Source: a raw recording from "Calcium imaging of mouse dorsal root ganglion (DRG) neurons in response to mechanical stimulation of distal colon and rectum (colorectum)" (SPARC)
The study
The authors image DRG neurons in ganglia still connected to the colorectum ex vivo, applying mechanical stimuli (distension, mucosal shear) and then chemical ones (acidic hypertonic solution, inflammatory soup), to characterise colorectal afferents and map them across thoracolumbar and lumbosacral ganglia.

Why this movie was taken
It is one of many recordings collected by ganglion and stimulus, not chosen for what it shows. It is the L6 ganglion of a male mouse, 22.8 weeks, zymosan group. VGLUT2 sensory neurons express GCaMP6f (brighter when calcium rises); widefield. From the file name, the stimulus is mucosal shear (fluid flow along the colorectal lining; 20-30 ml/min in the record); onset times are not recorded. Only a small share of the neurons serve the colon. Top: fluorescence, reduced in size. Bottom: same field, aligned, each spot's rise over baseline relative to its surroundings (black none, white 6%), lightly smoothed; it hides whole-field changes, and focus shifts, movement or debris can light it up; rings or crescents are probably dust. 175 frames, one in 12 of 2100, about 35 s (timed from this mouse's other recordings); brief events can be missed. Scale unknown.

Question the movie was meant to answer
Do any neurons in this ganglion change calcium during mucosal shear, and if so which and when?

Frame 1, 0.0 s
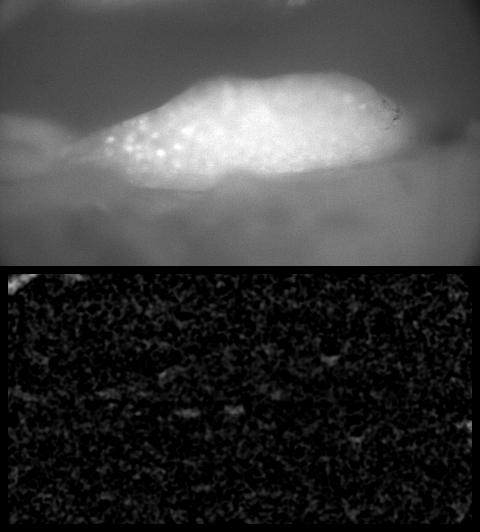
This L6 dorsal root ganglion holds the cell bodies of sensory neurons, each with one axon that splits toward the periphery and the spinal cord. A minority serve the colorectum; from other work, lumbosacral colorectal afferents travel mainly in the pelvic nerve, and some have endings in or near the mucosa that respond to light stroking or flow. Shear there should open mechanically gated channels (Piezo2 is a likely contributor) and trigger spikes. Spikes that reach the soma open voltage-gated calcium channels, and GCaMP6f brightens, so the recording asks which somata receive shear-evoked firing. Zymosan, used elsewhere to make the colon hypersensitive, might raise their excitability.

The ganglion now looks quiet. Somata stand out as bright spots clustered near one tapering end, with a few near the opposite end, while the middle is a diffuse glow from neurons overlapping in depth. Their brightness may reflect reporter level, resting calcium or sharper focus, and does not by itself mean firing. In the rise map, no compact, soma-sized signal stands clearly above the noise; the faint patches within the ganglion are smeared, and the strongest signal lies outside it, probably from tissue movement. Whether flow has begun is unknown.

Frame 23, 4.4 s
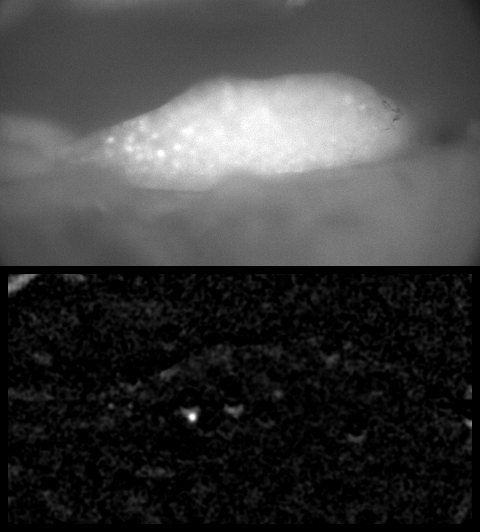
A single neuron appears to have switched from rest to activity, in two steps. Between about 2.4 and 3.2 s, a compact, soma-sized rise appears at the middle-facing edge of the bright cluster of somata and reaches about 6% above its opening level; it slips to about 4% by 4.0 s, then climbs back to 6% at 4.4 s. Two runs of spikes invading the soma and opening voltage-gated calcium channels would do this, the dip being a lull in which pumps gain ground. One spike is unlikely to suffice: in earlier recordings from this kind of preparation each spike usually added a little over 3%, and GCaMP6f recovered within 1-2 s (PMC6513768).

The rise sits against a faint crescent present earlier, probably dust, but the similar crescent beside it stays dim and steady while this spot brightens, so movement alone is a poor explanation. The other bright somata show only weak flecks, so the ganglion is not responding as a whole. That selectivity would suit a sparse colorectal afferent sensing shear, but with flow onset unknown, spontaneous firing remains possible.

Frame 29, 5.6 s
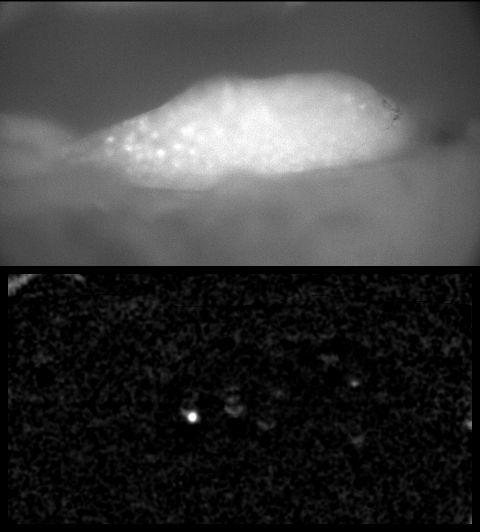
The active neuron gains more calcium and then levels off. Its signal climbs from about 6% at 4.4 s to about 10% by 5.0 s and stays there to 5.6 s, and its soma is now easier to pick out in the fluorescence itself. Calcium entry first outpaces pumping and buffering and then roughly matches them, which fits continued firing better than slow clearance after a single burst, though GCaMP6f's own lag may smooth the climb.

A second neuron may be joining. From about 4.6 to 5.0 s a small, compact spot emerges near the few bright somata at the opposite end of the ganglion and strengthens to between 2 and 3% by 5.6 s, still far weaker than the first. If real, it could be a later-recruited or more slowly firing afferent, or one lying deeper. The ganglion shifts slightly at 5.6 s, changing the dust crescents, but the spot was there before that. The rest of the ganglion shows no clear response, and the two onsets cannot yet be tied to flow.

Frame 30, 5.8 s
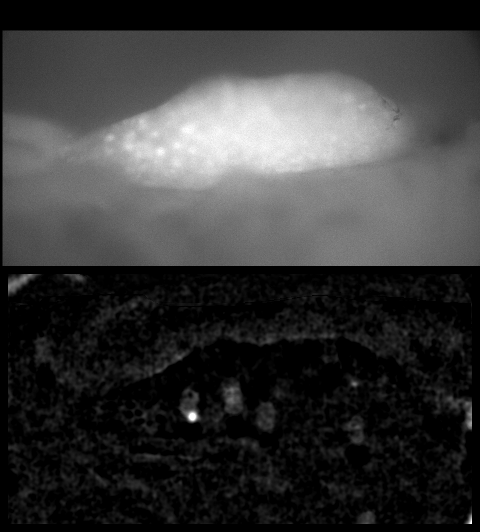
The ganglion is being jerked bodily between 5.6 and 5.8 s, while its calcium activity stays much the same. The tissue has jumped far enough that aligning it leaves a blank strip at the field's edge, and the somata look softer. The pull could come from flow starting, the colon contracting or handling of the preparation; the frames cannot say which, so it is not a reliable marker of shear onset.

The jump does offer a useful test. The active neuron stays bright and compact at the same place in the tissue, whereas the neighbouring crescents stretch into paired ovals, as dust fixed in the optics would. Its rise therefore belongs to a cell, most likely one still firing or slow to clear calcium. The candidate second neuron also keeps its place but is fainter, perhaps from blur, so it remains unconfirmed. The bright ganglion edge and darkened somata reflect displacement and blur, not new calcium entry or a fall in calcium.

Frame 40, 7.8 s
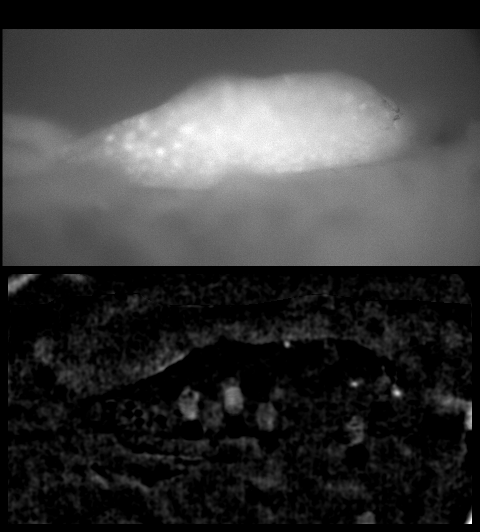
The first neuron is clearing its calcium, while two other cells appear to be loading theirs. The first neuron's signal has halved by about 7.0 s and is down to 2 to 3% by 7.8 s, hard to separate from the dust oval beside it. Its firing has probably slowed or stopped, letting pumps, exchangers and mitochondria overtake calcium entry. A fall over about two seconds means clearance is not slow, so the preceding climb and plateau were probably a spike train lasting about three seconds. Whether shear ended, the ending adapted or spontaneous firing stopped is unknown.

A spot on the upper margin climbs from nothing at 5.6 s to about 7% by 6.4 s and holds. The tissue jumped in a single frame and neighbouring points on the same edge do not brighten, so this slower climb looks like calcium entry begun at or just after the jerk. A second spot, at the far end below dark debris, grows from about 6.6 s to 6% by 7.8 s while the displaced tissue lies still and its focus is steady, so it is probably another neuron. Both could be answering whatever pulled the ganglion, or the pull itself. The second candidate stays compact, at about 4%.

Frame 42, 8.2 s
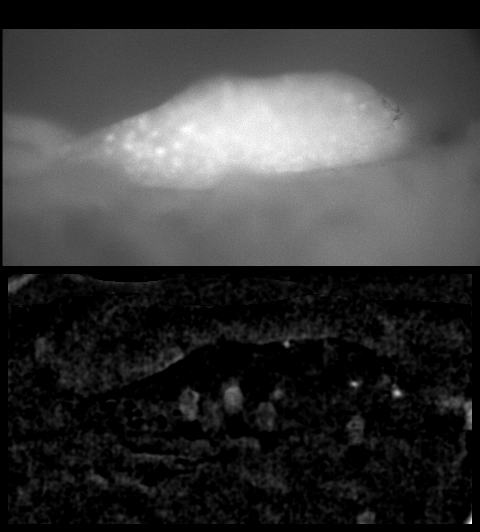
The first neuron continues clearing, with no new rise at its place beside the dust oval, so its firing has not visibly resumed. The activity has passed to others. The far-end neuron, below the debris, reaches its peak of about 6% at 8.0 s and begins to fall by 8.2 s, as its calcium entry slackens. The neuron on the upper margin holds a flat 6%, and the second candidate, near the opposite end, about 4%. Signals held this long fit maintained firing, although a focus change left by the jerk could contribute. The onsets are staggered by seconds, so these neurons are not being recruited together.

A weaker spot in the middle of the ganglion, just above another dust oval, becomes more distinct by 8.2 s. It strengthens while the neighbouring ovals stay as they are, which would fit a little calcium entry. However, it is only 1 to 2%, and a similar faint patch stood there in the opening second, so it is a doubtful candidate. Nothing links any of these cells to shear.

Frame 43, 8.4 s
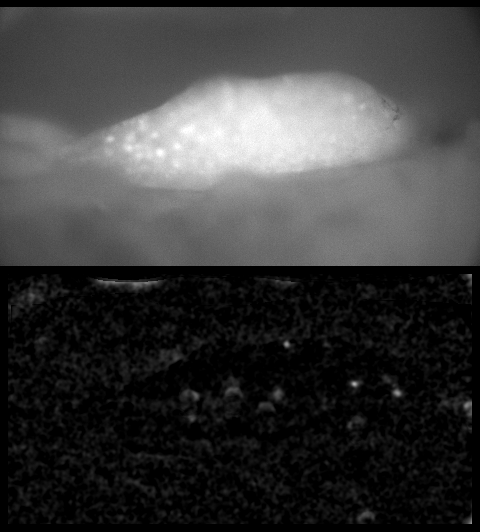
The ganglion is springing back toward its earlier position, and the return helps separate calcium signals from movement. As the displacement shrinks and the somata sharpen, the ganglion-edge glow fades and the dust ovals collapse to crescents. The margin neuron and the second candidate stay compact, in place and undiminished, which supports calcium held up by continued firing. The far-end spot also survives the return, already past its peak: having risen while the tissue lay still, it now looks like a neuron clearing a load.

The third candidate, in the middle, persists and stands out more clearly from the dust, but it is weak and sharper focus could contribute. The first neuron shows no clear renewed rise: a faint speck below its neighbouring dust crescent could be residual calcium or leftover dust contrast. The jerk has largely reversed without broad recruitment of somata. The cells that are active keep to their own courses, so the displacement is not producing their signals, though the pull could still have excited some of them. Any link to shear remains unknown.

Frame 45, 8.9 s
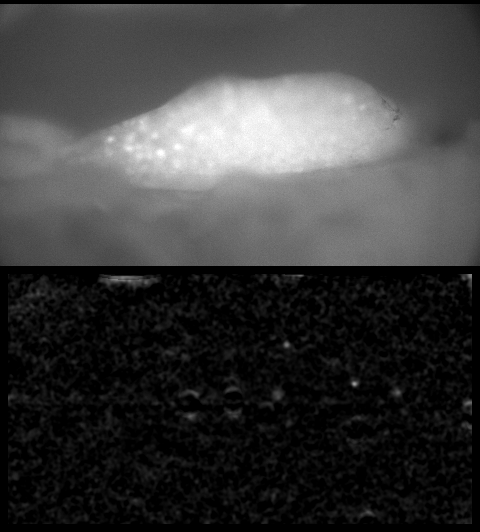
The far-end neuron is clearing its calcium as the ganglion settles, and no further neuron is visibly recruited. Its signal drops from about 4% at 8.4 s to under 3% by 8.9 s. It rose while the displaced tissue lay still and is still falling after most of the return is over, so pumps and buffers removing a calcium load explain it better than movement, though the last settling could deepen the drop. The ganglion-edge glow is gone by 8.9 s.

The neuron on the upper margin dips briefly but stays distinct, and the second candidate stays compact at about 4%; both fit continued firing, perhaps with small lulls. The third candidate, in the middle, is little changed while the dust crescent beside it fades, but it is too weak to be sure of. The first neuron shows no renewed firing: the speck below its neighbouring crescent now has a twin under the next crescent, so it is probably dust contrast more than residual calcium.

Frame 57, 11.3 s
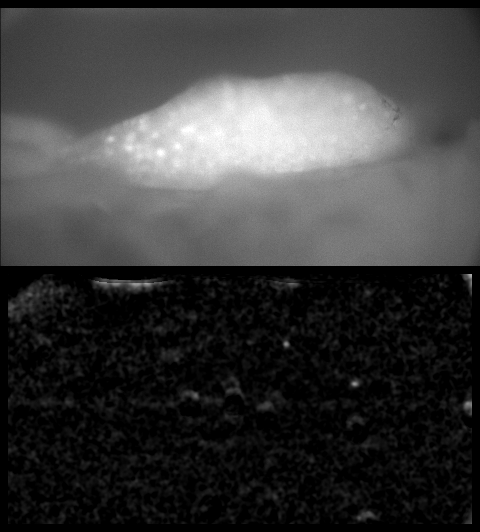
The ganglion's weakest signals have decayed, leaving two neurons with held calcium and no new recruitment. The far-end neuron is back near rest by about 9.7 s, completing a fall of less than two seconds from its peak, close to the 1-2 s that GCaMP6f needs to recover after single spikes in this kind of preparation (PMC6513768). Its firing therefore probably stopped soon after 8.0 s. The third candidate, in the middle, fades from about 9.3 s; it was either a brief, small calcium load or a leftover of the displacement.

The neuron on the upper margin stays near 6% and the second candidate near 4%, both compact and in place. Such flat signals, lasting many times longer than the indicator's recovery, need repeated spikes and fit tonic firing, though a lasting focus change would look equally steady.

At 11.3 s the tissue shifts again. A small brightening appears on the crescent beside the first neuron, but neighbouring crescents also change shape, so renewed firing is only a possibility. Nothing here can be timed against shear.

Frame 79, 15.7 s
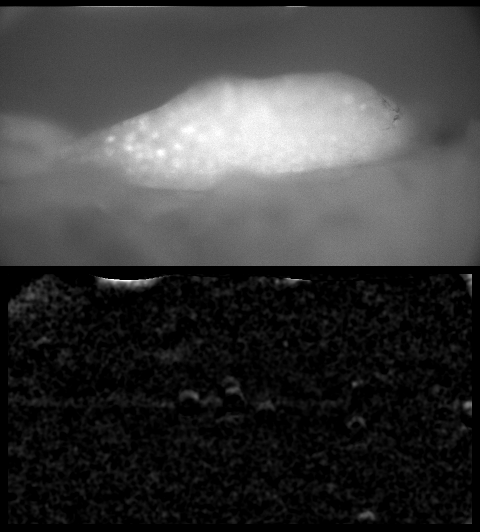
The two neurons with held calcium lose it in turn, each at its own pace. The margin neuron goes first: it drops from about 5% at 11.9 s to under 2% by 12.5 s, with no tissue shift at that moment. The second candidate keeps its plateau of about 4% to roughly 14 s, then falls to about 2% by 15.0 s and stays there, still visible, at 15.7 s. The somata stay similarly sharp and the dust crescents persist, so a single shared focus change explains the staggered losses poorly. That strengthens the case for two neurons.

The margin neuron's quick loss fits firing that stopped, letting pumps and exchangers clear calcium. The second candidate's step down to a lower level probably reflects a spike rate that fell without ceasing, as in an adapting afferent.

The first neuron shows no renewed rise: the brightening beside it at 11.3 s merges into a dust crescent. No new soma is clearly recruited, and whether shear has ended is unknown.

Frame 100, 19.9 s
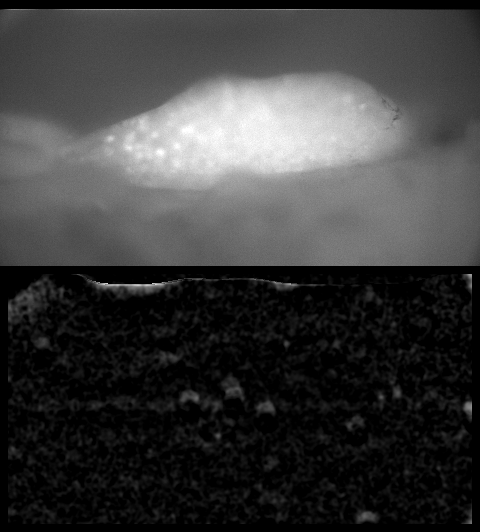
The second candidate finishes clearing its calcium, while a different neuron fires briefly. The second candidate, near the few bright somata at the opposite end, stays near 2% until about 17.9 s and is lost by about 19.3 s. Its whole decline takes some five seconds, which fits firing that tapered off instead of stopping abruptly.

On the upper margin, nearer the far end than the earlier margin neuron, a compact spot appears from about 16.9 s, peaks at 3 to 4% at 17.9 s and drops by 18.7 s. The tissue hardly moves meanwhile. Its size and one-second fall suit one or a few spikes in a separate cell.

From about 19.7 s the far-end site below the debris lights up again, at the same place as its earlier rise, so this neuron may be starting to fire a second time, although the tissue is drifting slowly. A fainter dot beside it and a speck on the lower margin near the notch are about as likely to be movement. The first neuron shows no clear renewed rise. With shear timing unknown, the low activity could mean adaptation, flow ending or simply a lull.

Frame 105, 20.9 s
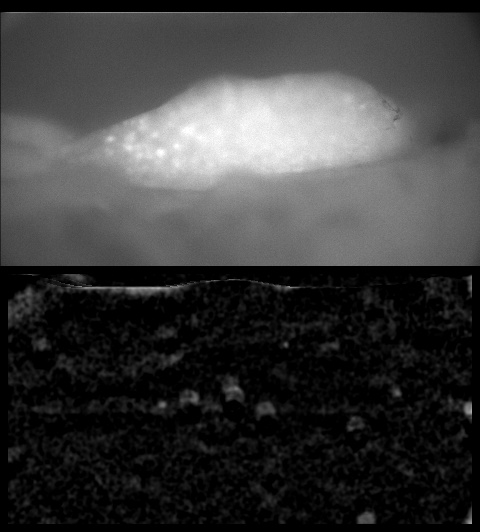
A neuron within the bright soma cluster is probably starting to take up calcium. No distinct signal stands at its place through 20.3 s; a faint one appears at 20.5 s and becomes a compact, soma-sized spot by 20.7 s that reaches about 3% at 20.9 s. A rise over a few tenths of a second that does not drop back fits one or a few spikes reaching the soma, with GCaMP6f still integrating the calcium entry. It lies deeper in the cluster than the first neuron, clear of the dust crescent, so this looks like a different cell. The tissue is drifting and a bright soma sliding slightly could mimic so small a rise, so it needs to persist.

The far-end neuron, below the debris, gives a short second rise: it reaches about 4% from 20.3 to 20.7 s and slips to under 3% at 20.9 s, as after a few spikes. The margin neuron near the middle also shows a weak signal again, building since about 19.5 s; the drifting bright edge beneath it leaves that less certain. The speck on the lower margin has faded. The first neuron and the second candidate stay quiet, and the link to shear remains unknown.

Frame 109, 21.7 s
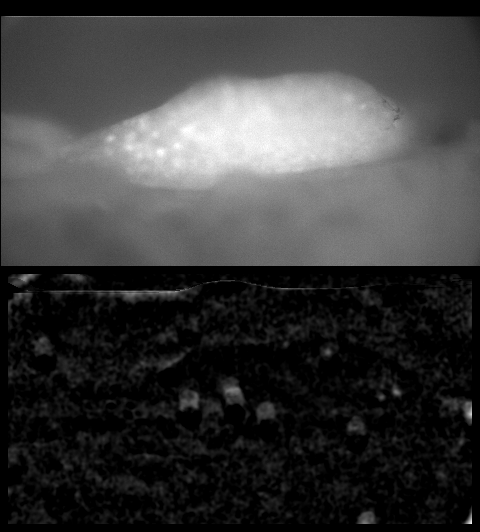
The neuron in the bright soma cluster has probably already cleared its small calcium load. Its spot weakens by 21.1 s, is barely visible at 21.3 s and is lost by 21.5 s, so my earlier reading of a rise that does not drop back was premature. The whole event lasts about a second, which fits one or a few spikes followed by extrusion and buffering, unlike the first neuron's sustained train. The tissue keeps drifting the same way while the signal falls, which argues against simple displacement. Still, a faint band crossing the field at its level fades with it, so an imaging contribution remains possible.

Elsewhere, a compact spot just inside the upper margin, toward the far end, sharpens out of a diffuse patch by 21.5 to 21.7 s, and a second dot joins the one near the far-end debris. Either could be a neuron gaining calcium, but the dust ovals and ganglion edge strengthen with the same drift, so both need to persist. Nothing yet ties this activity to shear.

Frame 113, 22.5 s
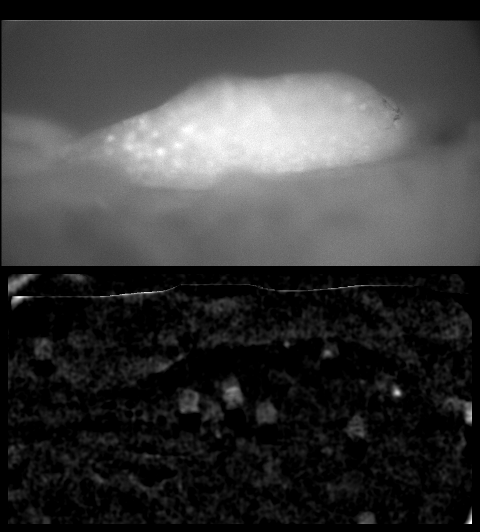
A neuron at the far end of the ganglion is gaining calcium again, this time more strongly. Its signal, beside the dark debris, had slipped to between 2 and 3% after its short rise near 20.5 s; it climbs from about 21.7 s to roughly 5% at 22.3 to 22.5 s. A small bright soma can now be picked out there in the fluorescence itself. A climb over less than a second fits spikes opening calcium channels faster than pumps can compensate, and the same site rose around 8 s while the tissue lay still, so this is probably a neuron firing repeatedly. Its fainter companion fades over the same interval, so the area is not brightening as a whole. The ganglion is still drifting, so focus or shifting debris contrast could add to the rise.

The spot inside the upper margin persists without building: it is strongest around 21.9 to 22.1 s and slightly weaker afterward. A small, held calcium load is possible, as is displacement. The margin neuron keeps its weak signal. The soma cluster shows no clear renewed firing, and any link to shear remains unknown.

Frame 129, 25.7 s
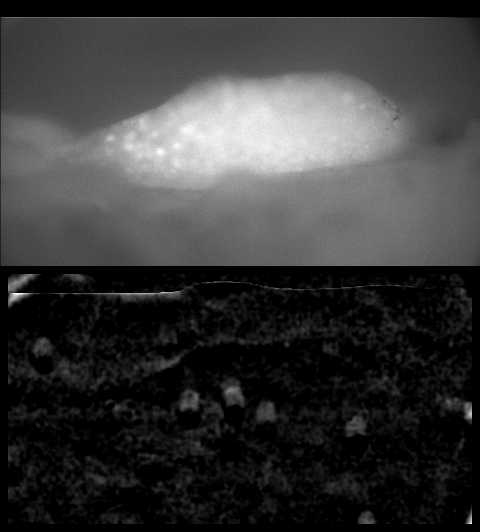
The far-end neuron peaks and then clears its calcium after a run of firing. Its signal, beside the dark debris, reaches about 7% at 23.3 s, stays above 5% to 24.3 s, is near 3% at 24.7 s and only 1 to 2% by 25.7 s, when the small bright soma can no longer be picked out in the fluorescence either. A plateau of one to two seconds followed by a fall over one to two seconds fits spikes slowing or stopping, so that pumps and buffering overtake calcium entry, much like the first neuron's decline. The tissue shifts partway back between 24.3 and 24.5 s, which could have deepened the drop, but the weakening starts before that and the dust ovals persist through it, so movement alone explains it less well.

The spot inside the upper margin fades more gradually, as a small calcium load or leftover displacement would. A speck on the lower margin near the notch, lit from about 22.5 s, vanishes in the very frame of the shift, which favours displacement there. The margin neuron keeps a weak signal. The soma cluster shows no new rise. The ganglion is again near rest, with shear timing unknown.

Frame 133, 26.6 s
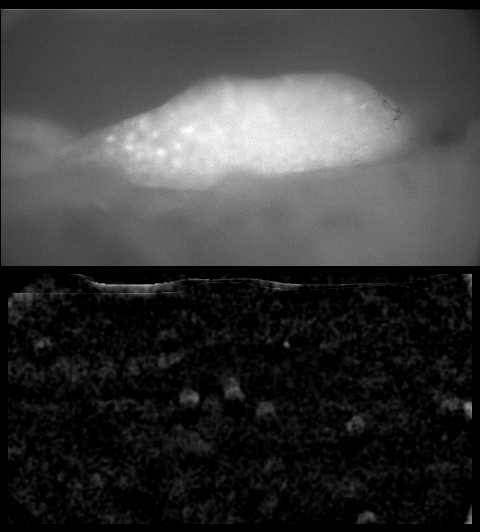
The ganglion is springing back toward its earlier position, and the neuron on its upper margin may be gaining calcium as it does. The spot lies exactly where the margin neuron was active from 6 to 12 s and has carried a weak signal since about 20 s. It is barely separable from the glow of the ganglion edge at 25.7 s, stands out by 26.4 s and is a little stronger at 26.6 s. Over those same last frames the edge glow and dust ovals shrink, so the spot is not simply following the displacement.

A few spikes opening somatic calcium channels could produce such a rise, in a neuron that would then be firing intermittently. However, the gain is small and sits on a steep brightness edge that has just moved, so it needs to persist.

The first neuron, the second candidate and the far-end neuron show no renewed rise. The soma cluster also stays quiet, with faint rings among its cells fading as the tissue returns, as displaced bright somata would. The return itself therefore recruits no broad response, and shear timing remains unknown.

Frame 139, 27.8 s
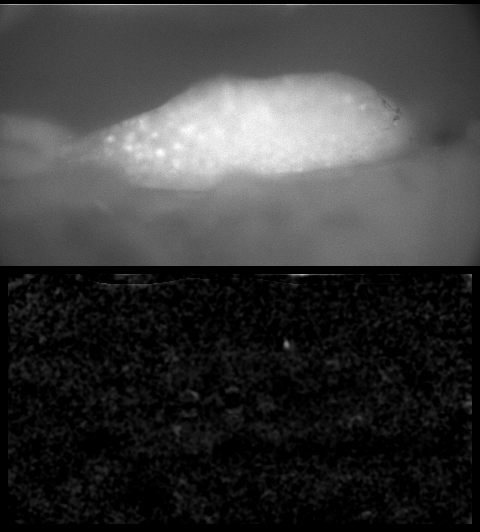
One cell at the ganglion's upper margin is probably holding raised calcium, and it is now the only clear candidate for activity. Its tiny spot persists in every frame from 26.6 s, dips around 27.2 s, then recovers and is strongest at 27.8 s. Such a small, uneven signal would fit intermittent low-rate firing, with each few spikes topping up calcium as pumps remove it, although the dip is close to the noise.

By 27.8 s the tissue has moved back close to its earlier position, and the dust crescents and other displacement patches collapse while this spot grows. That makes a simple displacement effect less likely and meets the need for persistence noted at 26.6 s. However, the spot looks smaller than the first neuron's and lies on the ganglion's bright edge, so a speck attached to the surface or a local focus change remains possible.

The first neuron, the second candidate, the far-end neuron and the soma cluster show no renewed rise. Whether the margin cell is responding to shear cannot be told.

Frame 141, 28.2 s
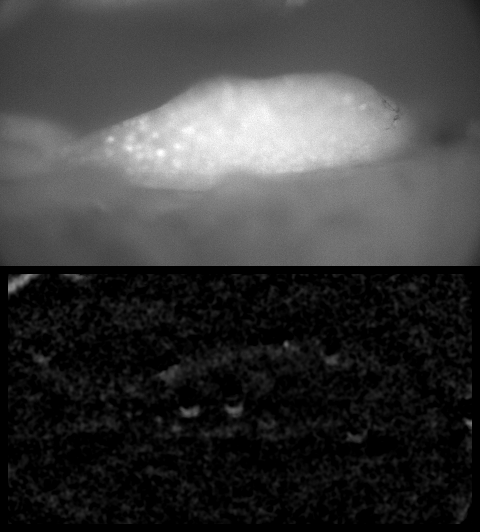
The ganglion is jerked again between 27.8 and 28.0 s, and no neuron is clearly recruited by it. A cup-shaped signal appears beside the first neuron's place, but its twin at the neighbouring crescent brightens equally and together with it. Dust displaced relative to the tissue would do this, so the first neuron has not visibly resumed firing. The returning glow along the ganglion's upper edge and the patches outside the ganglion have the same likely cause. The somata stay about as sharp and bright, which argues against a large focus change.

The candidate cell on the upper margin may be starting to clear calcium. Its spot keeps its place through the jerk but is slightly weaker at 28.0 s and clearly smaller by 28.2 s. Pumps overtaking calcium entry as firing slows could do this, but so could the shifting edge beneath it, so the fall is not secure. The second candidate, far-end neuron and soma cluster remain near rest.

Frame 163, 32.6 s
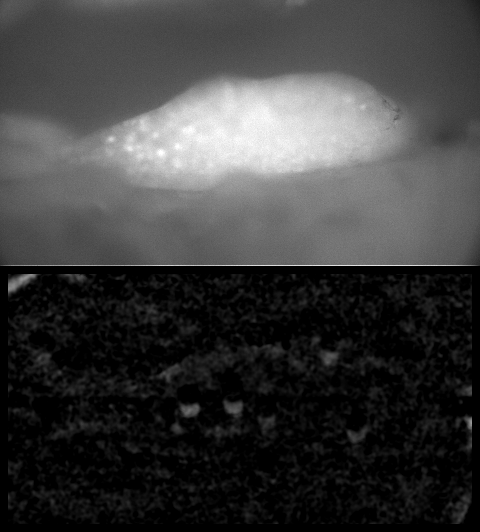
A neuron at the ganglion's upper margin, toward the far end, probably fires a short burst in this interval. Nothing distinct stands at its place at 29.0 s. A compact, soma-sized rise peaks at 5 to 6% at 29.8 s, is about 3% by 30.4 s and near rest by 31.2 s. A rise within about 0.8 s and a fall over the next one to two seconds fit a few spikes opening somatic calcium channels, with pumps and buffering then clearing the load. The same spot gave a smaller rise near 17.9 s, so this is most likely one cell firing twice, and a passing speck is unlikely. It sits beside a dust crescent on the ganglion's edge, but the other crescents brighten only slowly and persist after the spot is gone, so movement alone explains it poorly.

The earlier margin neuron, nearer the middle, is gone by 29.0 s without returning, so it is a separate site whose calcium has cleared. The first neuron, the second candidate and the far-end neuron show no clear renewed rise. Activity remains brief and scattered, with no demonstrable timing to shear.

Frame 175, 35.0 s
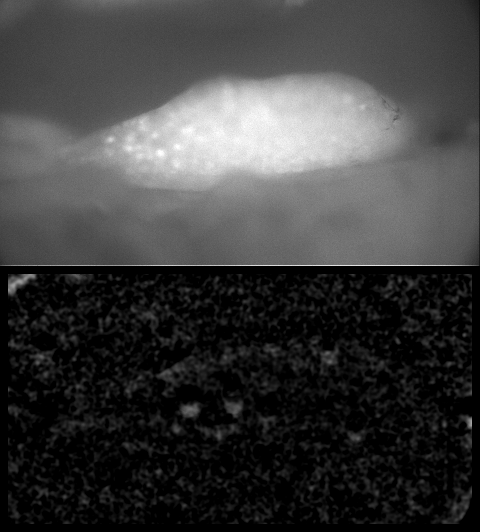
The ganglion ends the recording close to rest, with no neuron clearly recruited after 32.6 s. One weak spot at its lower margin, near the notch in its outline, emerges at about 32.8 s, reaches 2 to 3% around 33.8 to 34.2 s and then weakens. It is the place that lit up near 20 s and 23 s, so it could be a cell firing a few spikes at intervals, but it lies on a brightness edge and switches within a single frame, as small movements would make it do. A fainter fleck over a soma at the lower edge of the bright cluster creeps up to under 2%, a slow gain that could be calcium or focus. The dust crescents resemble those of the first five seconds, so the tissue lies near its opening position. The last frame is grainier, which makes its small losses unreliable.

Over the movie, the first neuron gives the most convincing response, loading calcium from about 2.4 s and largely clearing it by 7.8 s. The far-end neuron and the far margin cell each rise more than once, and the second candidate and the margin neuron hold calcium for seconds. This sparse, staggered activity could include shear-sensitive colorectal afferents, but without flow timing, spontaneous firing is equally possible.

